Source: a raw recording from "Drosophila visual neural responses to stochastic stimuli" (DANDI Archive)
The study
T4 (light edges) and T5 (dark edges) cells in the fly optic lobe detect motion by comparing signals from neighbouring points in space. T4 is excited by Mi1 and Tm3 and inhibited by Mi4 and CT1. The authors altered ion channel expression in single cell types and asked how input timing relates to speed tuning.

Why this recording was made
It is one of many from flies with different manipulations and controls, and was not chosen for what it shows. This living female carries RNAi against the potassium channel slowpoke in Tm3; T4 and T5 express GCaMP6f (brighter when calcium rises). Left: fluorescence, fixed contrast. Right: dF/F against each pixel's 25th percentile, -55.5% (black) to +383.6% (white). It covers 0 to 59.69 s, raw frames 1-780 of 12762, four averaged per frame (about 0.31 s each, taking the rate as 13 Hz; the series header says 3 Hz). Visual stimuli were used, but what was shown when is not stored. Scale is not recorded; the view may be rotated or mirrored. Stored frames appear already motion-corrected: black margins, jumps and edge bands can be artefacts, and stripes or uniform flicker are probably stray stimulus light. Averaging and smoothing hide fast or fine detail; bleaching is uncorrected.

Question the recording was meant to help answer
How do T4 and T5 respond to visual stimuli when slowpoke is reduced in Tm3, compared with controls?

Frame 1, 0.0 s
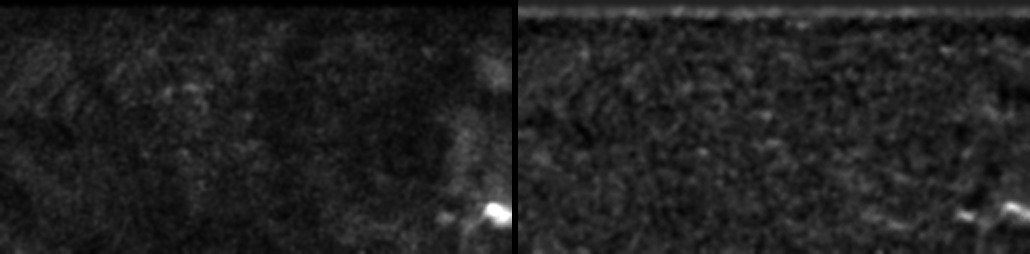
T4 and T5 are the fly's first direction-selective neurons. T4 dendrites sample the medulla and T5 dendrites the lobula, and both send axons to the lobula plate, where four layers each carry one preferred direction. A T4 cell compares inputs from neighbouring points in space, so the timing of fast excitation from Mi1 and Tm3 against inhibition from Mi4 and CT1 should help set which speeds drive it best. Slowpoke is a calcium-activated potassium channel that helps repolarize membranes, so knocking it down in Tm3 probably changes the time course of Tm3's output. T5 gets its main excitation from other Tm cells, which makes it a useful comparison within the same animal.

At this moment most of the labelled arbor is near resting calcium: GCaMP6f is dim across the neuropil, and dF/F is low and grainy, with no layer or column standing out. The exception is a compact, bright structure at one edge of the tissue, with a smaller neighbour, both above their own baselines. These may be active neurites or terminals, though slight tissue movement across a bright object would look similar. Faint patches of resting fluorescence suggest neuropil, but I cannot yet assign medulla, lobula or lobula plate.

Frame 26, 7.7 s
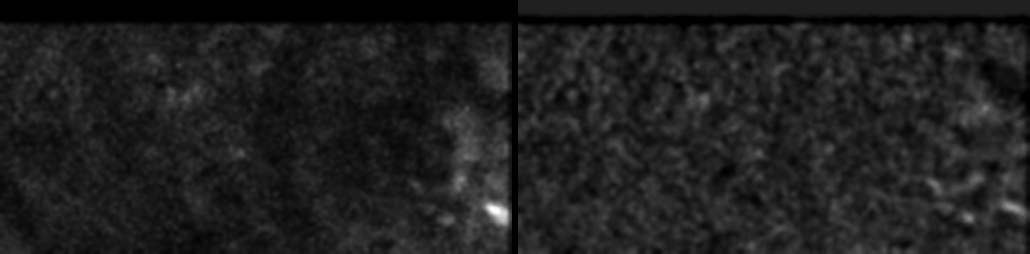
The labelled T4 and T5 arbor stays mostly quiet over these eight seconds: dF/F remains grainy, with no layer or column rising together, as a shared response to a moving edge might be expected to do. The elongated neuropil beside the bright structure is clearer from 2.5 to 5.2 s, with a faint dF/F streak along it. That could be a small calcium rise in a group of neurites, but the tissue also shifts during this time, so movement into better focus is just as likely.

At 6.5 s the neuropil blurs and the bright structure weakens and looks split, then re-forms by 7.7 s as the image position changes again. A brief brain movement, common in living flies, explains this better than firing. The bright structure persists throughout, which weakens my earlier suggestion that it is active: GCaMP6f decays within about a second after brief activity, so dense expression, or sustained calcium, is more probable. Nothing here yet bears on the Tm3 knockdown.

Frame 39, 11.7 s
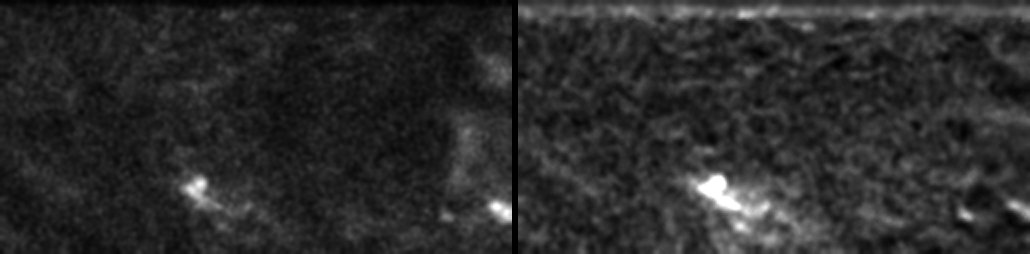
T4 neurites are probably beginning to report a light edge crossing the fly's view. Background light, apparently leaking from the display, climbs from about 8.5 s, and other work shows that T4 responds to brightness increments and T5 to decrements (PMC5582866). At 9.2 s a compact patch brightens among the long fibres on the side away from the edge neuropil, whose structures keep their form. A short pair of parallel neurites follows at 9.8 to 10.2 s. The tissue shifts at 9.8 s, adding streaks, but the pair persists at 10.2 s as the edge structures recover.

After about a second near baseline, neurites light up at 11.4 s at the field border level with the bright edge structure. By 11.7 s a neighbouring patch farther in exceeds the dF/F ceiling. Four other flies of this dataset, two of them without Tm3 knockdown, also become active between about 9 and 13 s. Brain movement would not be shared between animals, so a common visual stimulus is the better explanation, although the stimulus is not stored. Nothing here isolates Tm3.

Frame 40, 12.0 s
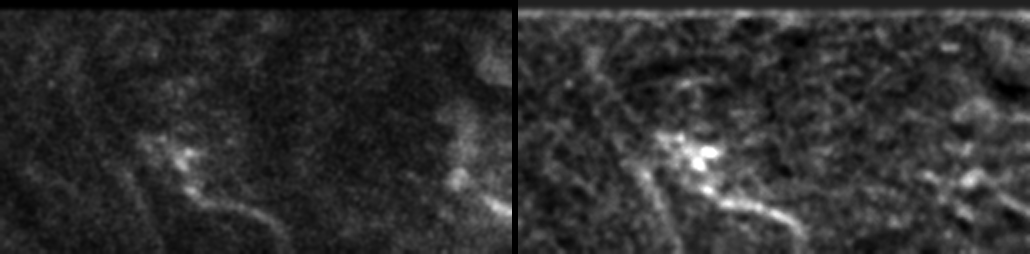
The calcium response is passing to the next T4 neurites along the arbor, as expected if a visual edge reaches neighbouring columns in turn. In 0.3 s the active zone advances by about a tenth of the field height, away from the end level with the bright edge structure. The patch of 11.7 s gives way to a beaded tuft on a thin, curving process that runs back toward it, and a second slender neurite brightens alongside. New sites light up while the earlier ones decay, so no neurite has to move or remodel.

Some tissue movement is also present, because the bright edge structure flattens into a streak, but its position changes by less than 1% of the field height. That is far too little to carry the active zone so far. In the slowpoke RNAi control without a driver, activity is advancing along the arbor at this same time. The tuft resembles a terminal arbor with its axon, although a dendritic arbor is not excluded. The rise fits a light edge and so T4, but it does not show what Tm3 contributes.

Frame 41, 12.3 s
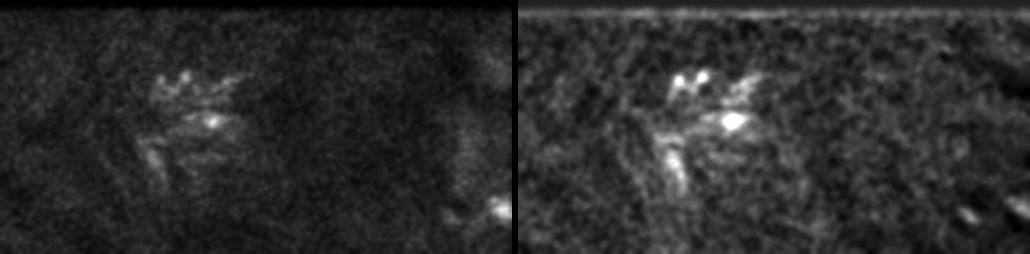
The T4 response keeps advancing through neighbouring columns, so another part of the arbor now carries the calcium. Its centre moves on by roughly a fifth of the field height in 0.3 s, in the same direction as before. One bright swelling, a short neurite segment to one side and two bead-like spots on short stalks light up ahead of the tuft seen at 12.0 s. The beads and swelling could be terminals or varicosities of neighbouring cells, caught as the edge reaches their receptive fields.

The long curving process is lost in the same step. GCaMP6f signal does fall this fast in these neurites: in the control without a Tm3 driver, active sites typically keep only about a third of their peak 0.3 s later. Disappearance is therefore compatible with calcium decay and does not require the neurite to leave the plane. The bright edge structure regains its compact form and shifts only slightly, while the adjoining neuropil fades, so a small focus change may alter which branches look sharp. The step does not separate Tm3's contribution from that of the other inputs.

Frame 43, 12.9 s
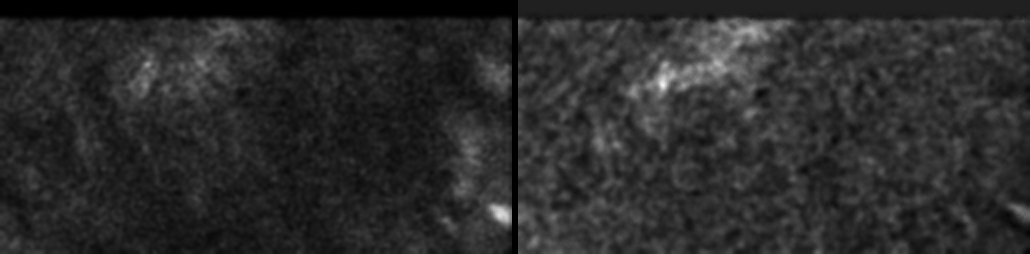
The wave of T4 activity nears the far end of the imaged arbor. At 12.6 s a dense, branched cluster exceeds the dF/F ceiling, with one bead beside it, and lies farther from the bright edge structure's end than anything lit before. By 12.9 s that cluster has faded and the remaining signal is a weaker, diffuse band reaching the opposite field border. Since 11.4 s the active zone has crossed about two thirds of the field height in one direction, while the edge structures have shifted by only a few percent of it.

A steady, one-way progression of this kind is what retinotopic columns should show as an edge crosses the visual field. The cluster probably contains terminals of several neighbouring columns. Each site is bright for only one or two time steps, which suits brief drive followed by fast decay. Small depth changes may still affect fine detail. Because the display brightened as this began, the sweep probably belongs to T4, but the edge direction on the eye is not recorded and Tm3's share of the drive cannot be read from it.

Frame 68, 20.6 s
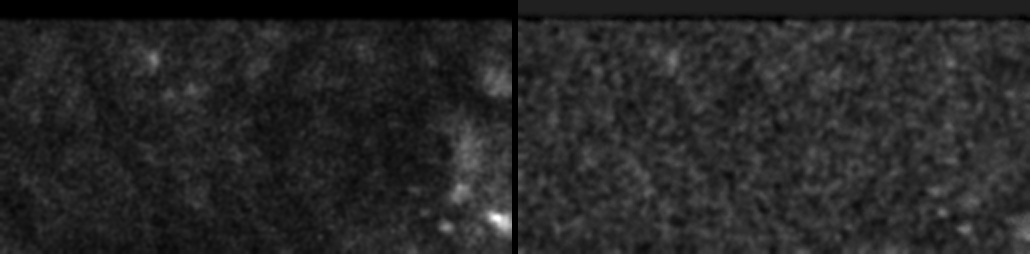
The T4 response leaves the imaged part of the arbor, and most T4 and T5 neurites return to near resting calcium. At 13.2 s the last bright terminals sit at the field border opposite the bright structure's end, completing the sweep that began at 11.4 s. By 14.8 s little but noise remains. Background light stays high, so the display is probably still bright: these cells fall silent without motion, as direction-selective cells should, and do not track brightness alone.

One neurite near that border is the exception. It brightens at 16.3 to 16.9 s, again at 18.5 s and at 19.7 to 20.3 s, and only a faint spot is left at 20.6 s. At 16.9 and 18.5 s it comes close to the dF/F ceiling. The edge structures nearly keep their form during the later flashes, so repeated calcium transients in one cell are more likely than drift into focus, although the first flash accompanies a tissue shift. No such signal was seen there before the display brightened. The cause could be spontaneous activity or local flicker, and it cannot be assigned to T4 or T5.

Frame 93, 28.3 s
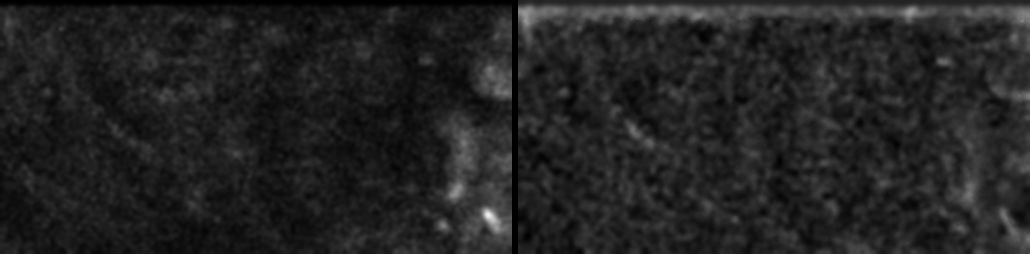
T5 neurites are probably now reporting a dark edge, because a second wave of calcium crosses the arbor as the background light falls. A slender neurite near the field border lights up first, at 21.8 to 22.5 s, ending in a swelling near the earlier flashing spot. At 22.8 s a diffuse patch rises beside it. The main wave starts at 23.4 s nearer the bright structure's end, becomes two wavy neurites at 24.3 s and bead-like swellings near the dF/F ceiling at 24.6 s, and fades close to the opposite border by 25.2 s.

This repeats the direction of the 11.4 to 13.2 s sweep in largely the same band. Four other flies also respond or brighten at about 23 to 25 s, weakly in the slowpoke RNAi control without a driver, and their background falls too. T5 responds to brightness decrements (PMC5582866), which makes T5 the likelier source. The edge structures shift little from 23.4 to 24.9 s, then distort at 25.2 and 28.0 s, so faint streaks at those times are mostly movement. The arbor is otherwise quiet by 28.3 s.

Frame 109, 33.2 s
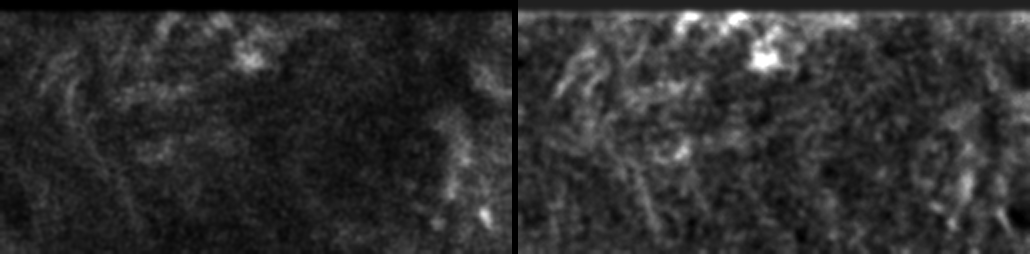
T4 neurites begin a new wave, probably to a second light edge, after about four seconds near resting calcium. The background light starts to rise again, and by 32.6 to 32.9 s thin fibres brighten while the edge structures keep their form: one straight fibre first, then several neurites near the field border. By 33.2 s a dense cluster at the border opposite the bright structure's end exceeds the dF/F ceiling, with long, curving fibres and diffuse patches rising more modestly. Axons probably become visible together with the terminals they supply.

The wave therefore starts at the end where the earlier sweeps finished, which would suit an edge moving the opposite way. All four comparison flies also become active near 33 s, including both without Tm3 knockdown, so the response is almost certainly visual. Tissue movement is real at 33.2 s, because the edge structures shift and sharpen, and it probably adds streaks and faint patches. It cannot explain the fibres that rose before it. The stimulus is not stored, and one response of this kind does not separate Tm3 from T4's other inputs.

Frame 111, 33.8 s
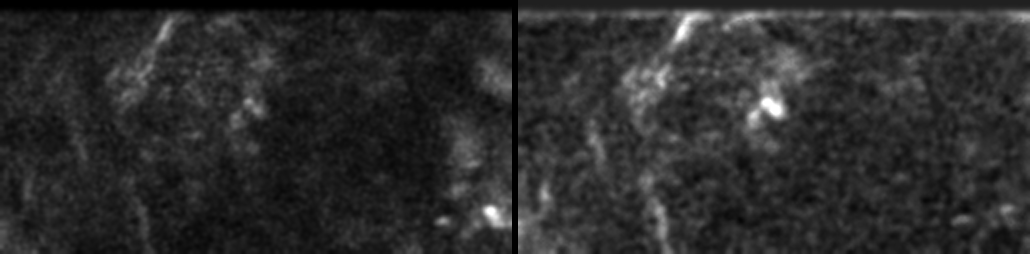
The T4 response moves inward from the field border, recruiting the next terminals along the arbor. At 33.5 s the border cluster brightens further and shows a thin process toward a branched neurite, while the long curving fibre sharpens. By 33.8 s a smaller, lobed cluster is active farther from the border and the border cluster has faded. A straight fibre nearby now ends in a fine, branched tuft. The change reflects different neurites becoming bright in turn; no neurite needs to move or grow.

The wave now heads toward the bright structure's end, opposite to the 11.4 to 13.2 s and 23.4 to 25.2 s sweeps. Reversed order along a retinotopic arbor is what an edge moving the other way would produce. The edge structures are still displaced at 33.5 s but match their usual form by 33.8 s, so movement sharpens or blurs some branches without carrying the cluster. The fibres may be axons leading to these terminals. Both this fly and the flies without Tm3 knockdown show the wave, so its presence alone says nothing about slowpoke.

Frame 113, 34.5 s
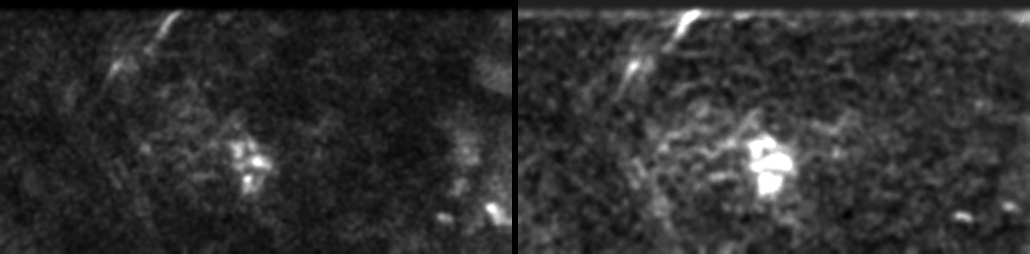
Neighbouring T4 columns continue to be recruited in sequence, as a moving edge would drive them. At 34.2 s the active cluster has two bright lobes and a thin, beaded side process ending in a swelling. By 34.5 s three packed lobes, mostly above the dF/F ceiling, lie still nearer the bright structure's end. Since 33.5 s the centre of activity has advanced by about a third of the field height, while the edge structures have stayed within about 1% of it and kept their form. A whole-brain shift cannot explain that difference.

The lobes are probably bouton-like swellings of several T4 terminals. They lie nearer the edge neuropil than the neurites that answered the opposite sweep at 12 s, by roughly a tenth of the field width at the same level. T4 terminals are sorted by preferred direction into lobula plate layers (PMC5582866), so this lateral step suggests a different direction layer. The straight fibre near the field border holds its place and stays bright, consistent with an active axon. The strength of the response in one fly cannot be credited to the loss of slowpoke in Tm3.

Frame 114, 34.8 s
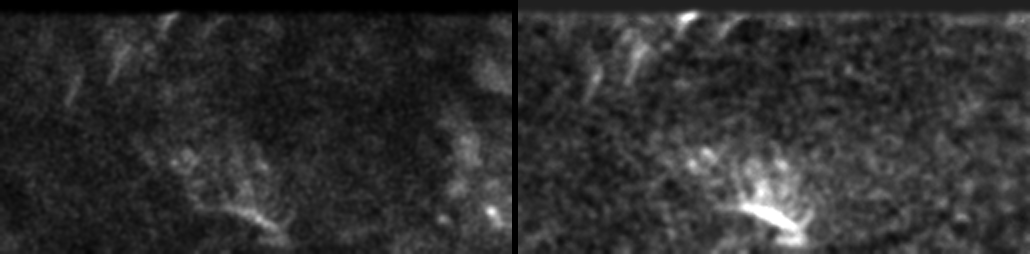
The T4 wave reaches the next neurites toward the bright structure's end, and the lobes active at 34.5 s decay behind it. Within 0.3 s a thick, oblique neurite segment lights up, with faint, finger-like branches fanning back toward where the lobes were. The advance is about a sixth of the field height, continuing the steady progression since 33.5 s. The edge structures again stay almost still and near their dF/F baseline, so a change of plane is unlikely to be the main cause.

Fast loss of the lobes fits GCaMP6f here: in the control without a Tm3 driver, active sites keep only about a third of their peak one time step later. The fan may be terminals still carrying some calcium together with a neurite or bundle that serves them. The straight fibre near the field border breaks into several short, roughly parallel segments, perhaps neighbouring axons active to different degrees, although a slight tilt could contribute. A light edge makes T4 the likely source, because the background brightened as this wave began, but no single-cell identity or Tm3 effect is resolved.

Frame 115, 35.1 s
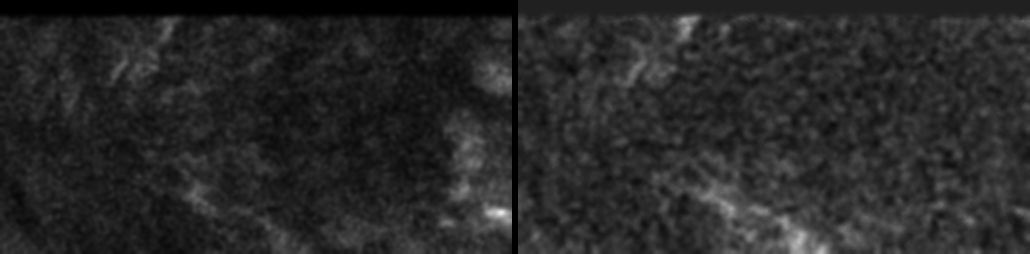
The T4 wave is leaving the imaged arbor at the end level with the bright structure. The thick segment and its branches have lost most of their signal in 0.3 s, and a dimmer, broken band on a similar slant reaches farther toward the field border. Its centre has advanced beyond the 34.8 s site, in line with the motion since 33.5 s, so it probably marks the last columns recruited together with fading signal in those just passed.

The wave has crossed about two thirds of the field height in 1.6 s. The bright edge structure flattens into a streak, as it did at 12.0 s, which shows a small tissue movement and may blur the band. It keeps its place, however, so movement does not account for the crossing. Near the border where the wave began, some fibres persist at a weaker level, as axons might if their calcium decays more slowly or if they serve other columns. The slowpoke RNAi control without a driver shows a wave in the same direction at this time, so the response belongs to the shared stimulus and is not specific to the Tm3 knockdown.

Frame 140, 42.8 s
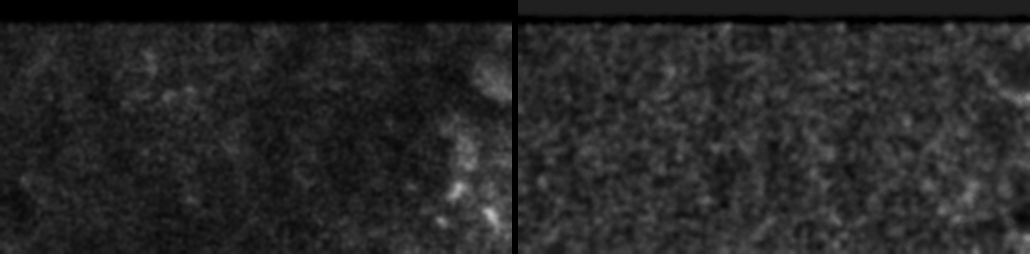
The T4 and T5 arbor returns toward resting calcium once the wave has passed, although the background light remains high. The slanted band is gone by 35.4 s and the last border fibres fade by about 36 s. From 36.6 to 37.8 s a bundle of parallel fibres and a diffuse glow beyond it brighten on the side away from the edge neuropil, strongest at 36.9 s, and are lost by 38.8 s. The edge structures keep their form, so late calcium in another part of the arbor is more likely than drift.

A single neurite near the field border then fires repeatedly: it is bright from 39.4 to 40.6 s and again at 41.8 to 42.5 s, and near baseline at 42.8 s. This is where a neurite flashed between 16.3 and 21.2 s, also after a light wave and under a bright background, and it was silent when the background was low. Recurrence with the edge structures nearly steady supports calcium transients in one cell, through spontaneous activity or sensitivity to steady light. Its identity is unknown, and nothing here compares Tm3 knockdown with control.

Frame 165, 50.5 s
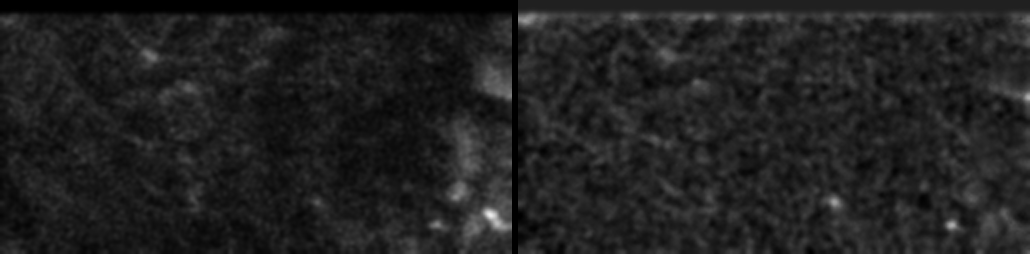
A second dark edge probably sweeps the arbor, driving T5 terminals in turn. A patch lights up at 45.5 s at the field border opposite the bright structure's end, and activity then advances through branched neurites at 46.2 s, an angular cluster at 46.5 s and several terminals and fibres at 46.8 s, reaching the bright structure's end at 47.1 s. This repeats the direction and much of the band of the 33 to 35 s wave, but more weakly. The edge structures shift by only about 3% of the field height while activity crosses about 70% of it.

The background light falls as the wave ends, here and in four other flies, which also respond at about 45 to 48 s. A darkening display makes T5 the likelier source, as it did at 23 to 25 s. Two long, straight fibres away from the edge neuropil remain visible at 47.4 to 48.0 s and fade slowly, perhaps axons with slower decay. By 50.5 s only small spots stand out, one isolated and one beside the edge structure; these could be single neurites or slight drift. T5 does not receive Tm3 as its main drive, so it is a useful internal comparison, not a test of the knockdown.

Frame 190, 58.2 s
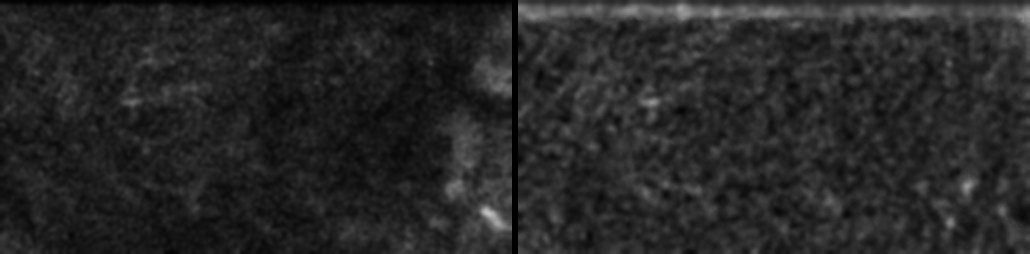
The T4 and T5 arbor rests for several seconds while the background is low, then begins to respond as the light rises again. The isolated spot from 50.5 s is gone by 51.7 s, and its partner beside the bright edge structure keeps recurring weakly in the same place, so that one is probably a stably labelled neurite drifting in focus. Patchy dF/F at 51.1 and 52.6 s coincides with distortion of the edge structures and is mostly movement.

From 56.0 to 57.2 s a patch brightens among the long fibres on the side away from the edge neuropil, and by 57.8 to 58.2 s a short pair of neurites rises deeper in. These are the places, and the order, of the weak signals at 9.2 and 9.8 to 10.2 s, about 48 s earlier, again under a rising background. The four other flies repeat their own responses after the same interval, most weakly in the driverless control. Calcium driven by a repeating light stimulus therefore explains the patch and pair better than changing focus, although movement at 57.2 s adds streaks. They may be fibres or branches serving another part of the visual field.

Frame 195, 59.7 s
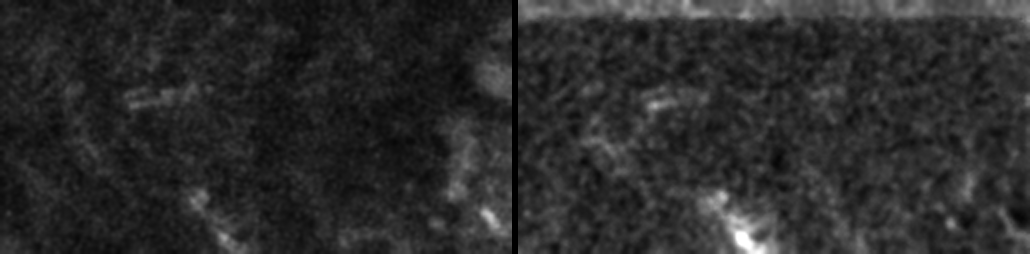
T4 neurites are probably being driven by another light edge. The arbor is quiet from 58.5 to 59.1 s. At 59.4 s signal appears at the field border level with the bright structure, while the tissue shifts and the edge structures blur. By 59.7 s a thick, oblique neurite rises to the dF/F ceiling there, a curved fibre shows, and the short neurite pair from 58.2 s sharpens in the same place. The neurite lies near the site lit at 11.7 s, early in the first light sweep.

Timing argues for calcium: the background is rising again, the patch and neurite pair came first as they did before 11.4 s, and the whole sequence repeats after about 48 s. The comparison flies are also active at 58 to 59.7 s, with waves running in their first light-edge direction where a direction can be followed. Movement at 59.4 s is real and may help sharpen the fibres, but the edge structures have mostly recovered when the neurite is brightest. The excerpt ends as the wave starts, so its course and decay are unseen, and no effect of slowpoke loss in Tm3 can be judged.

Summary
T4 and T5 compare inputs from neighbouring points in space to detect motion direction, and here they respond in waves that travel along their arbor. Light edges probably drive T4 at 11.4-13.2, 33.2-35.1 and from 59.4 s, and dark edges T5 at 23.4-25.2 and 45.5-47.1 s. The background light rises around the first kind and falls around the second. The first light and dark waves run one way, the second pair the other way. The cycle restarts after about 48 s.

Each wave crosses much of the field in under two seconds, while the edge structures shift by only a few percent of it. Different neurites light up in turn, and each site keeps about a third of its peak 0.3 s later, as in a control. Movement is real at 6.2-6.5, 9.8, 25.2, 28.0, 33.2 and 59.4 s, but does not cause the waves. Between waves most neurites rest. The persistently bright structure is probably densely labelled.

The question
Partly. With slowpoke reduced in Tm3, T4 and T5 still appear to respond to moving edges of both polarities and in both directions. Four other flies, including a driverless slowpoke RNAi control and an Mi4-driver control, respond at the same times, so the activity is almost certainly visual, although the stimulus is not stored.

The movie does not show how the knockdown changes the response. The edges seem to come at one speed, so there is no speed tuning. Scale, depth and expression differ between flies, and one clip of each cannot support comparing amplitude or timing. In other work, blocking Tm3 output reduced sensitivity only to fast edges (cited in PMC5582866), so several speeds would be needed.

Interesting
1. Waves in opposite directions light neighbouring bands, about a tenth of the field width apart, while light and dark waves in the same direction share a band (map correlations 0.52 and 0.45, against -0.03 to 0.26 for opposite directions). Three of the four other flies show the same. This suggests axon terminals in two adjacent lobula plate layers, with T4 and T5 sharing a layer. Moderate to high confidence. Logged edge directions and a layer marker would test it.

2. One neurite near the field border fires repeatedly in both bright intervals, in about half the frames at 14-22 and 38-45 s, but almost never in the dark ones. It could be spontaneously active or sensitive to steady light. Low confidence about the cause. Long steady bright and dark displays would separate these.

3. A patch and then a neurite pair brighten about two seconds before the first-direction light waves, at 9.2-10.2 and 56.0-58.2 s. They may view a part of the visual field that the edge reaches first, or belong to another neuropil. Low confidence. Mapping receptive fields with local bars would tell.

